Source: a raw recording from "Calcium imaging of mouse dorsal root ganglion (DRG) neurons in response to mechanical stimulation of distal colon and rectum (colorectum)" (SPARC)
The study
The authors remove mouse colorectum with its spinal nerves and DRGs still attached, keep them in Krebs solution at 32–34°C, apply mechanical and then chemical stimuli to the colorectum, and image whole ganglia to find which neurons respond and where they lie.

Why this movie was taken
It is one of many recordings, from several spinal levels and animals, made to survey responses. Here: T13 ganglion, female, 20.1 weeks, zymosan group. The stimulus, read from the file name, is mucosal shear (fluid flow along the colorectal lining; 20–30 ml/min in the record); onset times are not recorded. VGLUT2 sensory neurons express GCaMP6f (brighter when calcium rises); few of a ganglion's neurons serve the colon. Top: widefield fluorescence, reduced in size. Bottom: the same field, aligned, showing each spot's rise over baseline relative to its surroundings (black none, white 4%), lightly smoothed; it hides field-wide changes, and focus shifts, movement or debris can light it up; rings or crescents when tissue shifts are probably dust. 175 frames, 0–34.8 s, one kept in 12, so brief events can be missed. Scale not recorded; the record's frame rate does not fit this file.

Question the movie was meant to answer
Do any neurons in this ganglion change their calcium signal during the recording, and if so, which, when and for how long?

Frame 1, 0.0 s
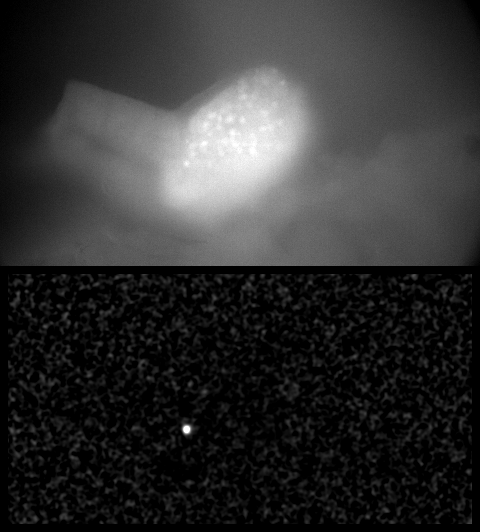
The T13 ganglion holds the cell bodies of sensory neurons, each with an axon that splits, one branch running to peripheral tissue and the other to the spinal cord. VGLUT2 neurons carry GCaMP6f, so the oval ganglion glows with individually visible somata, while the attached nerve or root on one side is dimmer, being mostly axons. Shear along the colorectal lining should open mechanically gated channels in the endings of the few colonic afferents. Their spikes travel to the ganglion and, by invading the soma, open voltage-gated calcium channels there, so GCaMP6f brightens. Intracolonic zymosan is used elsewhere as a largely non-inflammatory model of colorectal hypersensitivity (PMC3477568); one recording cannot test whether it changed these neurons.

One neuron already stands above its baseline in this first frame. Its compact, round signal coincides with a bright soma at the ganglion's margin, near where the nerve trunk joins, which favours a real cell over drifting debris. The other somata are bright but show no clear local rise, so their glow probably reflects reporter content and resting calcium rather than firing. Because the rise was under way before filming began and stimulus onset is unknown, this cell may be answering shear, firing spontaneously or recovering from earlier activity; its time course should help narrow this.

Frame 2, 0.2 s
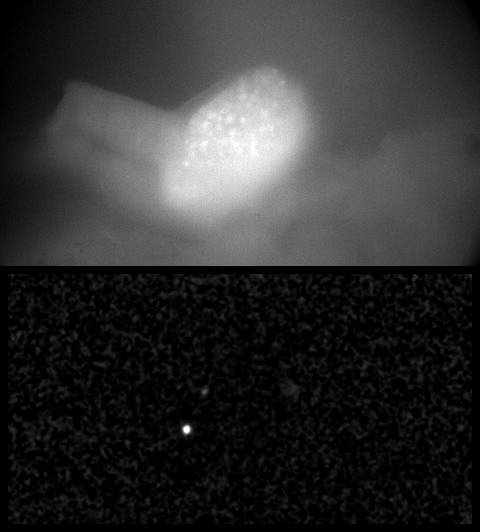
The first neuron keeps its calcium high: its compact signal still fills the display range at the same soma, so any change above 4% would be hidden. A steady-looking level over 0.2 s says little about firing, because GCaMP6f takes a few tenths of a second or more to decay and soma calcium clears more slowly still. Continued spikes or slow recovery from an earlier burst would look alike.

A second neuron also holds raised calcium. A small spot lies over a resolved soma deeper along the same trunk-facing side of the ganglion, among the visible cell bodies. It was already faintly present at 0.0 s and looks clearer now mainly because the background flicker is lower, so this is probably an elevation under way before filming, like the first neuron's, rather than a response starting here. A broader, fainter patch near the opposite margin could be an active neuron below the focal plane, but is too diffuse to assign to one cell yet.

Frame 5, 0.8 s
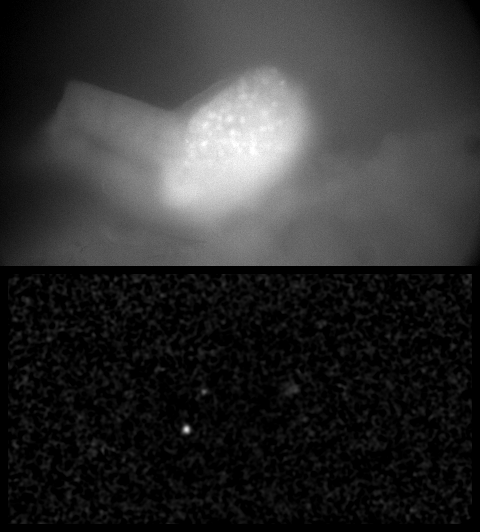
The first neuron is now lowering its calcium, so filming probably caught the falling phase of an earlier burst. Its rise over baseline roughly halves between 0.2 and 0.8 s, and the soma also looks dimmer in the raw fluorescence. Spiking has probably stopped or slowed, letting membrane pumps, exchangers and internal stores remove calcium faster than it enters. A focus change would have to dim this one soma and spare its neighbours; the spot stays compact and in place while the second spot does not fade with it.

That second spot persists over the same soma through every frame, well above the background flicker, and the tissue shows no measurable sideways shift. A modest, lingering calcium elevation, about 2 to 3%, fits best: this neuron is either firing a few spikes or clearing an earlier load slowly. The broad patch near the opposite margin also persists and strengthens a little. Its round, blurred outline is what an active soma below focus would give, though no cell is resolved beneath it.

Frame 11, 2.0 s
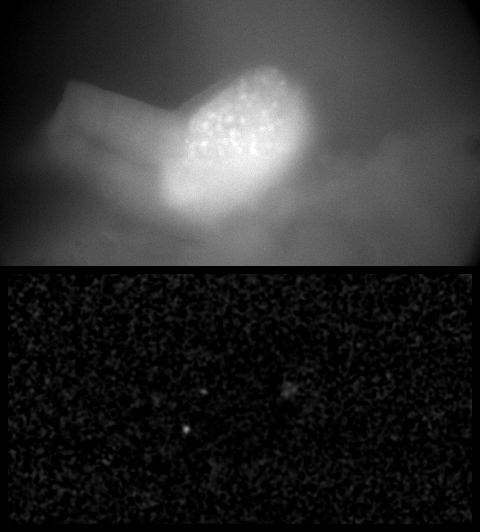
The first neuron is still clearing calcium, but not in one smooth fall. Its signal pauses and recovers slightly around 1.2 to 1.6 s, then drops to about 3% above baseline by 2.0 s, always at the same soma. In this type of preparation somatic GCaMP6f usually recovers within 1 to 2 s of a spike and begins to summate above about 0.5 spikes per second (PMC6513768). The small rebound therefore makes sparse residual spikes a likely reason for the long tail, although slow release of calcium from mitochondria could add to it.

The second neuron stays modestly elevated over its own soma, with no clear trend; it too may be firing at a low rate.

The broad patch near the opposite margin strengthens and peaks at about 1.8 s, some 1% above its surroundings. It is rounded and rises while the other two do not, and the ganglion shows no measurable sideways shift, so a neuron below the focal plane, its light diluted by overlying cells, is now the likelier explanation.

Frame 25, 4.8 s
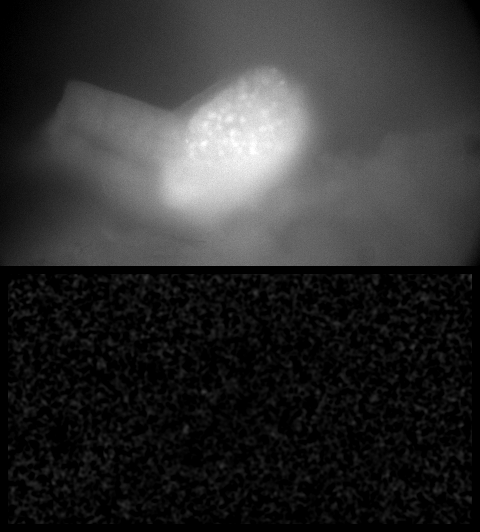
The first neuron has cleared most of its excess calcium by 3.8 s, so pumps and exchangers have brought it close to rest, but it is not silent. A small rebound interrupts the fall at about 2.6 s, and a second, clearer one rises at 4.0 s, peaks at 4.2 to 4.4 s at about 2% and is mostly gone by 4.8 s. That later rise spans several frames at the same soma with no movement of the tissue, so it is probably a real transient from one or a few spikes.

The second neuron dips around 2.8 s, recovers by 3.4 to 3.8 s and is declining by 4.8 s, as sparse spikes on a falling load might produce.

The broad patch weakens by 2.8 s, partly recovers at 3.8 s and fades by 4.8 s, keeping its place throughout. A round source that rises and falls at one site probably is a neuron below focus. These three sources were all raised when filming began and have all subsided, which could reflect a shared earlier stimulus or coincidence. The other resolved somata show no convincing local rise.

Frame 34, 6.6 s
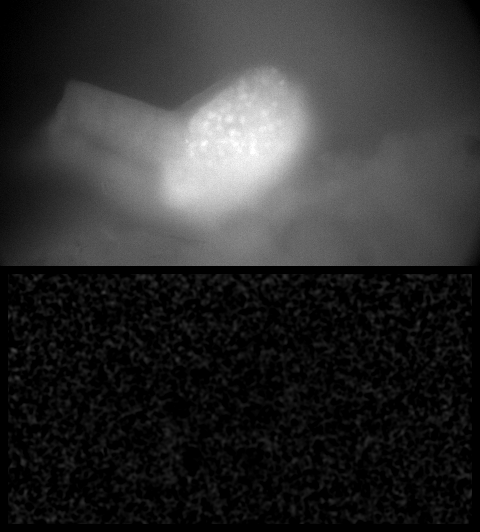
The ganglion is falling quiet, with no strong calcium rise between 5.2 and 6.6 s. The first neuron gives one more weak flicker around 5.6 s, under 1%, and is at baseline by 6.2 s. Any spikes now are too few to load its soma for long. The second neuron's signal fades gradually rather than abruptly and is lost in the background by about 6 s, completing an elevation that lasted at least five seconds from the start of filming. A trace of the opposite-margin source lingers, too weak to say whether its cell is still firing.

By 6.4 to 6.6 s, faint dark patches and a diffuse, slightly brighter area appear along the trunk-facing margin. They are barely outside the flicker and the tissue has not measurably shifted sideways, so their cause is unsettled; they have no soma-like shape and I would not read them as firing.

Most other somata remain bright in raw fluorescence without local rises, which still fits resting reporter signal. This silence cannot distinguish absent shear from shear that does not engage these neurons, most of which probably serve tissues other than the colon.

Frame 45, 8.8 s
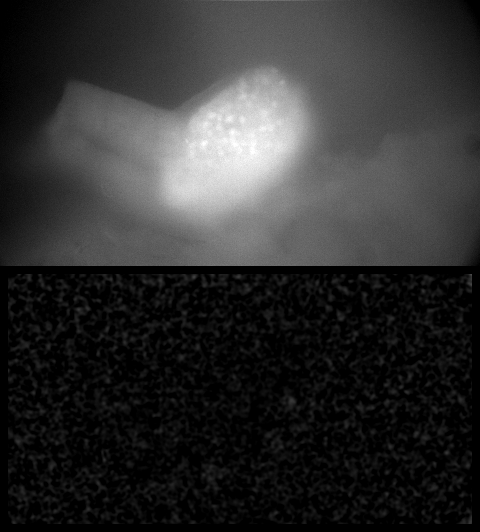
The first neuron stays at rest between 7.0 and 8.8 s. The second neuron, among the resolved somata, shows at most a faint rise around 7.0 to 7.4 s, compatible with a spike or two but too weak to count.

The opposite margin is more active. A diffuse patch there strengthens from 7.0 s and by 8.8 s has a more compact centre, about 0.7% above its surroundings. Its centre lies slightly nearer the lower end of the ganglion than the source seen at 1.8 s, by less than the width of one blurred cell, so it may be a neighbouring neuron or the same light spread differently. A second patch farther down that side appears briefly around 8.0 s, and diffuse patches reach the lower margin by 8.8 s. Sideways movement is too small to explain these changes. However, several edge sites wavering together could come from a slight change of focus or tilt as well as from deep neurons firing, so I would call the upper patch only a possible responder.

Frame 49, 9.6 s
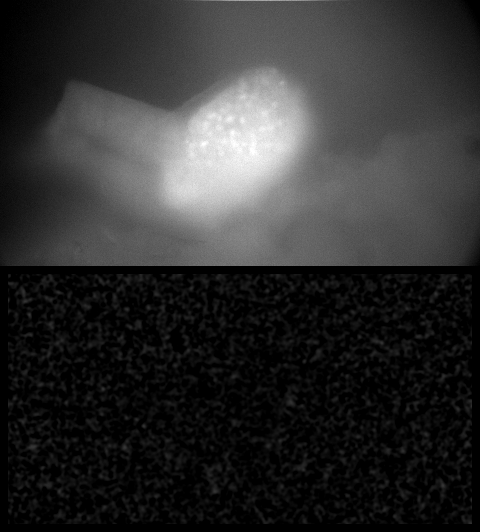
No resolved soma shows a calcium rise that I would call a response. The first neuron remains at rest, now more than four seconds after its small transient at 4.4 s.

The changes are along the ganglion's opposite and lower margins. A patch on the lower part of the opposite side strengthens at 9.0 to 9.2 s and is close to background by 9.6 s, while the lower margin brightens at almost the same moment. The patch above them keeps its place and remains raised throughout, which is longer than noise would allow and could be a deep neuron with sustained low-rate firing. The two brief patches, rising together, could be blurred neurons sharing an input, but a slight change of focus along this rounded edge would also light them together. The tissue has hardly moved sideways, so sideways drift is the least likely cause. None of these sources has a visible soma, and I would not count them as responders.

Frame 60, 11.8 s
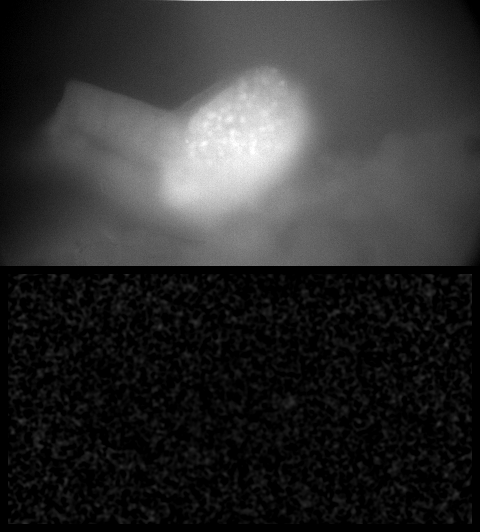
No resolved neuron gives a convincing calcium response, and the first one stays at rest: its soma shows no rise through 11.8 s.

The uncertain activity remains along the opposite and lower margins. The upper patch on the opposite side stays raised at 10.0 to 10.4 s, weakens by 11.0 to 11.4 s and is present again in the same place at 11.8 s. At 10.4 to 10.6 s a second rounded patch lies below it, with a weaker one at the lower margin; both are fading or lost by 11.0 s. Holding one site and waxing and waning is what a deep neuron firing at a low, irregular rate might do, its light blurred by overlying tissue. Against that, the three edge sites tend to brighten together and none lies over a resolved soma, so a slight focus change or tilt of the ganglion could contribute; sideways movement is too small. The upper patch is the best candidate of the three because it lasts longest, but it is still only possible.

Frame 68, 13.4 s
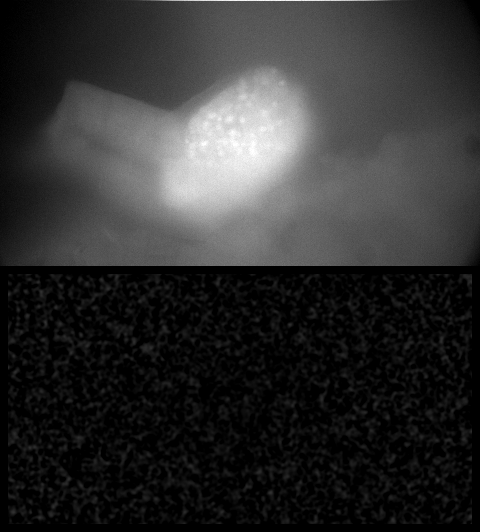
The ganglion falls quiet again, and no resolved neuron loads enough calcium to stand out from the flicker. The first neuron is still at rest at 13.4 s, roughly nine seconds after its small transient at 4.4 s. The trunk-side soma that was elevated at the start is at rest too.

The upper patch on the opposite margin keeps its place until about 12.6 s and is then lost, with a vague second brightening below it at 12.4 s. Its elevation therefore lasted several seconds at one site, which fits a deep neuron that has now stopped firing, although a slow drift in focus cannot be excluded without a resolved soma. The faint spot at 13.4 s lies just beyond the nerve trunk, away from the ganglion's somata, so it is probably noise or debris. If shear is being applied now, it is not driving detectable firing in the neurons we can resolve.

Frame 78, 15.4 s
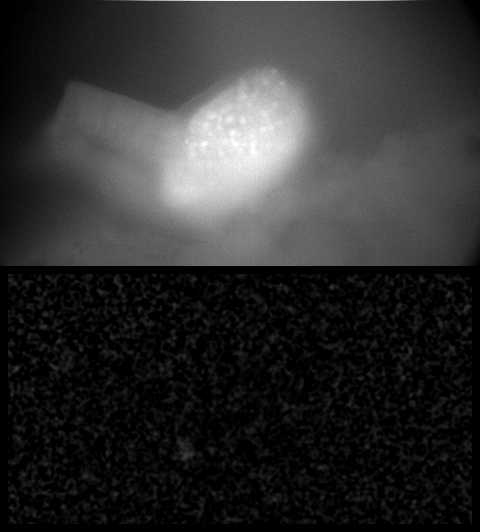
A neuron in the blurred lower part of the ganglion, near its trunk-facing margin, is probably starting to take up calcium. A patch emerges from the flicker at about 14.6 s, is clear at 14.8 s and strengthens through 15.4 s, staying in one place; a faint brightening there at 14.0 s is too weak to count as its start. This build-up at one site fits spikes repeatedly opening calcium channels faster than pumps and exchangers clear the load. The patch is wider and less crisp than the first neuron's signal, and no soma is resolved beneath it, as expected if the cell lies out of focus and tissue scatters its light.

It is still weak, well under 1% above its surroundings in the raw fluorescence, but it rises without partners along the other margins and without any shift of the tissue. That makes it a better candidate than the edge patches that wavered together between 8 and 11 s. The first neuron remains at rest.

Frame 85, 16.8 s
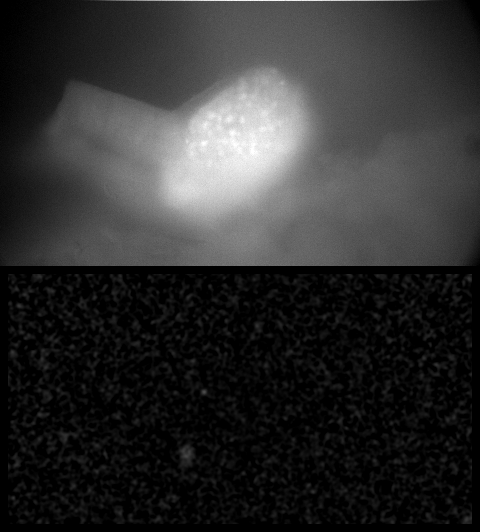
The neuron in the blurred lower part of the ganglion has gained most of its calcium and now holds it, so I count it as a probable responder. Its signal stays in one place, climbs most steeply before about 15.6 s and then rises only slightly to about 0.9% by 16.8 s, with no matching dips or rises along the other margins. A level kept up for over a second after the climb fits repeated spikes, entry nearly balancing clearance; a single brief burst should already be decaying. The rise looks small partly because out-of-focus light from neighbouring cells dilutes it.

A second, smaller source becomes detectable at about 16.0 s among the resolved somata toward the trunk and is clearer by 16.8 s. It lies on the same soma as the second spot of the first few seconds, so this in-focus neuron, quiet since about 8 s, is starting to load calcium again. Near-coincident onsets in the two cells could reflect a shared shear stimulus, or chance.

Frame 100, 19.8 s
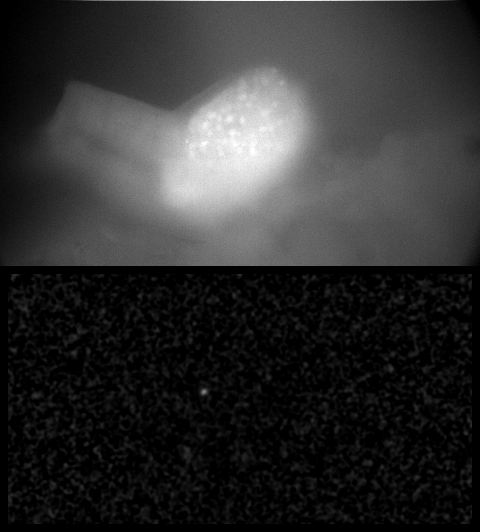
The in-focus neuron among the resolved somata keeps gaining calcium, so I now count it as a responder. Its signal stays compact and fixed, climbs from faint at 16.8 s to clearly bright by 19.2 s, and remains near that level at 19.8 s, roughly 3.4% above its resting level. A rise spread over two to three seconds is slower than a single brief burst should give, so its axon is probably delivering repeated spikes, each adding calcium before the soma has cleared the last load. Levelling off would mean entry and clearance are nearing balance, but one or two frames cannot establish that.

The blurred lower neuron is less steady: its signal dips around 18.0 s, recovers by 18.4 to 18.8 s, then weakens to roughly half its peak by 19.6 to 19.8 s without reaching background. Its firing has probably slowed rather than stopped. These diverging courses argue against one tissue shift causing both signals. Shear could still drive both, through endings with different thresholds or adaptation, but so could unrelated spontaneous firing.

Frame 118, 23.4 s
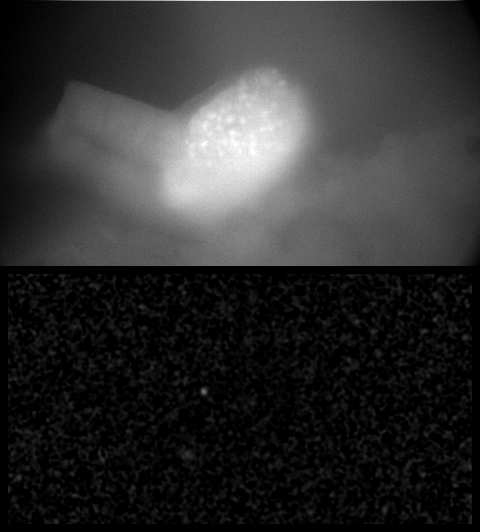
The in-focus neuron now holds its calcium at a plateau, so entry and clearance are close to balance. Its compact signal stays at one soma with little change from 19.8 to 23.4 s. The first neuron lost most of its load within about three seconds, so a level held this long probably needs continued spiking. That fits a slowly adapting afferent under maintained shear, but also regular spontaneous firing.

The blurred lower neuron stays active at a lower level: its patch is faint through 21.6 s, strengthens at 22.2 to 22.8 s and weakens again by 23.4 s. Irregular low-rate firing could produce this waxing and waning, though slight focus changes could add to it.

A third neuron probably joins beside it, farther from the trunk. A rounded, blurred patch emerges at about 20.0 s, peaks near 21.0 s at roughly 0.7% and is almost gone by 21.8 s, a brief rise and fall at one site with no measurable shift of the tissue. With no soma resolved there, the cell probably lies below focus. For about two seconds all three sources are active together.

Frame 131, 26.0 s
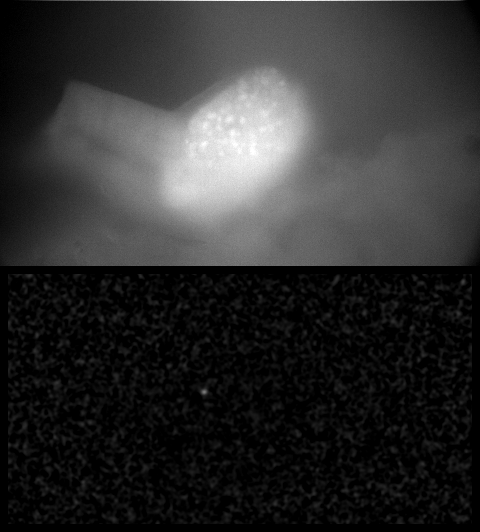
The in-focus neuron still holds its calcium above baseline, almost ten seconds after its signal first appeared at 16.4 s. Its compact spot stays at the same soma, dims a little around 24.8 s and is slightly brighter again by 26.0 s. That dip is close to the frame-to-frame flicker, so it need not mean a pause in firing. Overall the level is perhaps a little lower than at 23.4 s, as if spiking were slowing slightly, but it is not the steady fall the first neuron showed once its calcium entry dropped. Continued spiking therefore remains the likeliest explanation, with slow release from mitochondria possibly helping.

The blurred lower neuron drops out: its patch is barely traceable at 23.8–24.2 s and lost in the background from 24.8 s. Its firing has probably stopped or become too sparse to detect, though it has faded and returned before. The neighbouring deep patch does not reappear, and no new soma joins in.

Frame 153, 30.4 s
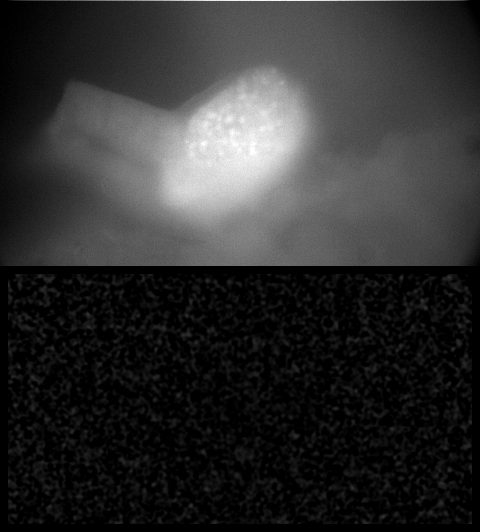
The in-focus neuron is no longer taking up enough calcium to hold its plateau and returns to rest. Its compact signal falls in steps from about 26.2 s, with a small recovery near 27.8 s, is weak but still traceable at 28.2 to 28.8 s and reaches the background at about 29.0 to 29.2 s, so the elevation lasted about 13 s from its first detectable rise near 16.0 s. The whole decline takes about three seconds, much as in the first neuron. That supports repeated spiking, rather than slow clearance alone, as what sustained the plateau, and the uneven fall suggests firing thinned out rather than stopping at once. Shear may have ended, the ending may have adapted or a spontaneous bout may have finished; without stimulus timing these look alike.

The first and blurred lower neurons stay at rest, and no other soma takes over. Faint diffuse patches near the lower and opposite margins at 30.4 s barely exceed the flicker. The lower one lies where the third source brightened around 21 s, but it is still too weak to count.

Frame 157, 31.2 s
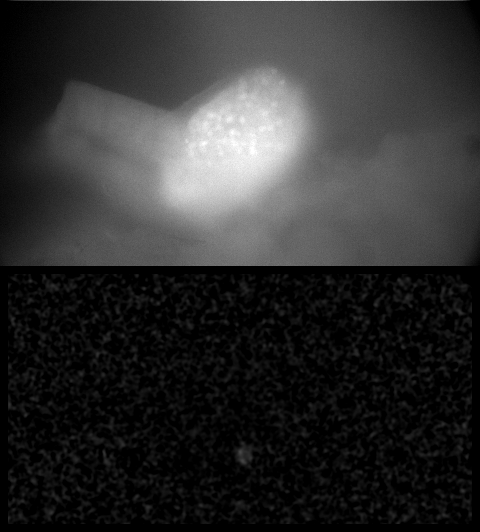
A neuron in the blurred lower part of the ganglion, on the side away from the trunk, is probably loading calcium again. Its signal strengthens at every step from 30.6 to 31.2 s and becomes a rounded, roughly soma-sized spot well above the flicker. It sits at the same place, and with about the same width, as the patch that came and went at 20.0 to 21.8 s, so this is most simply the same cell firing a second time. The faint patch at 30.4 s was probably the start of this rise.

A climb over most of a second fits several spikes arriving in quick succession, each opening calcium channels before the soma clears the last load. No soma is resolved beneath it, so the cell probably lies below focus. Return to one fixed site, with no matching dips or rises along the other margins, makes a tissue shift unlikely.

The in-focus neuron stays at rest. The two overlapped around 20 to 21 s but not now, so if one stimulus drives both, it does not recruit them in the same way each time; independent spontaneous firing would also fit.

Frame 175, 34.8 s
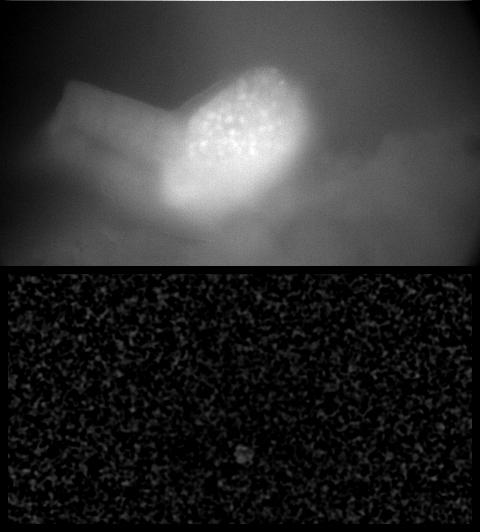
The neuron in the blurred lower part of the ganglion keeps its calcium raised until the recording ends, so I now count it as a probable responder. After its rise its signal dips slightly at 31.8 s, recovers to its highest level, about 1%, near 33 s and is still raised at 34.8 s, always at the same place. Two earlier neurons cleared most of their load in about three seconds, and somatic GCaMP6f in this type of preparation usually recovers within 1 to 2 s (PMC6513768). A level held for over three seconds therefore probably needs continued spiking, with calcium entry nearly balancing clearance. Filming stops before any full decline, so this second elevation lasts at least four seconds, against about two for the first. The stronger flicker at 34.8 s spans the whole field and is noise, not ganglion-wide firing.

The in-focus neuron stays at rest. A faint patch beside it, near the trunk-facing margin, builds to 33.0 s and is nearly gone by 33.6 s; it could be another cell but is too weak to count.

Overall, a few neurons were active, some of them more than once, for about 2 to 13 s at a time. Without stimulus timing, shear responses and spontaneous firing remain indistinguishable.

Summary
T13 sensory neurons carry spikes from peripheral endings toward the spinal cord. Spikes that invade the soma open calcium channels and brighten GCaMP6f; pumps, exchangers and stores then clear the calcium. Most somata showed no local rise. Three sources were raised when filming began. A neuron at the trunk-facing margin fell from about 8% to 1% by 3.8 s, then gave a small transient at 4.0–4.8 s. An in-focus neuron was modestly elevated until about 6 s, and a blurred source at the opposite margin peaked near 1.8 s and faded by 4.8 s. Weaker edge patches at 7–13 s were unsettled. A blurred lower neuron then probably rose at 14.6 s, waxed and waned, and ended by about 24.5 s. The in-focus neuron rose again from about 16 s, held a plateau from about 19 to 26 s, probably through repeated spiking, and reached baseline by about 29 s. Another blurred neuron, farther from the trunk, probably rose twice: at 20.0–21.8 s, and from 30.4 s until filming ended. No local sign of ganglion-wide recruitment appeared. Because the frame rate is uncertain, so are durations and kinetic arguments; at the 100 frames per second reported for this type of preparation (PMC6513768) all times would shrink to about 0.6 of those given.

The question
Partly answered: some neurons do change their calcium. Two are convincing: the first (0.0 to about 3.8 s, plus 4.0–4.8 s; its true onset was missed) and the in-focus neuron (0.0 to about 6 s and about 16 to 29 s; clear at 23.4 s). Three blurred sources are probable neurons: the lower one near the trunk (14.6 to about 24.5 s), the one farther from the trunk (20.0–21.8 s and 30.4 s to beyond 34.8 s), and one at the opposite margin (0.0 to about 4.8 s, with weaker traces after). The 13.4 s frame shows the quiet interval. The edge patches at 7–13 s may be deep neurons or a slight focus change; sideways tissue movement was too small to explain them. The movie cannot show whether shear caused any rise, because onset is unrecorded, nor whether these cells serve the colon. Brief events and shared, field-wide changes could be missed.

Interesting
1. At least two neurons were active twice. The weak spot of the first seconds lies on the soma that shines at 23.4 s, and the deep patch at 21.0 s lies where the late one brightens at 31.2 s, ten seconds apart. Confident of the matched positions, moderately sure each is one cell; full-rate traces with timed, repeated shear would show whether the repeats follow the stimulus.

2. The first neuron stands out in raw fluorescence at 0.0 s but is hardly distinguishable from its surroundings at rest, while many bright somata show no local rise. Resting brightness may therefore be a poor guide to activity, and dim responders easily overlooked. No matching focus change was found, so its dimming was probably calcium; a calcium-independent marker would separate expression from resting calcium. The same site also brightened briefly, once, near the end of a recording of this field made probably during distension. That could mean a muscular-mucosal afferent or a spontaneously active cell; timed stimuli would decide.

3. Activity overlapped in part: three sources were raised at the start and three again around 20–21 s, yet the last rise came after the in-focus neuron fell. This could reflect different shear thresholds and adaptation, or unrelated spontaneous firing. Low confidence, given five sources; timed shear steps, no-flow controls and retrograde colonic labelling would test it.

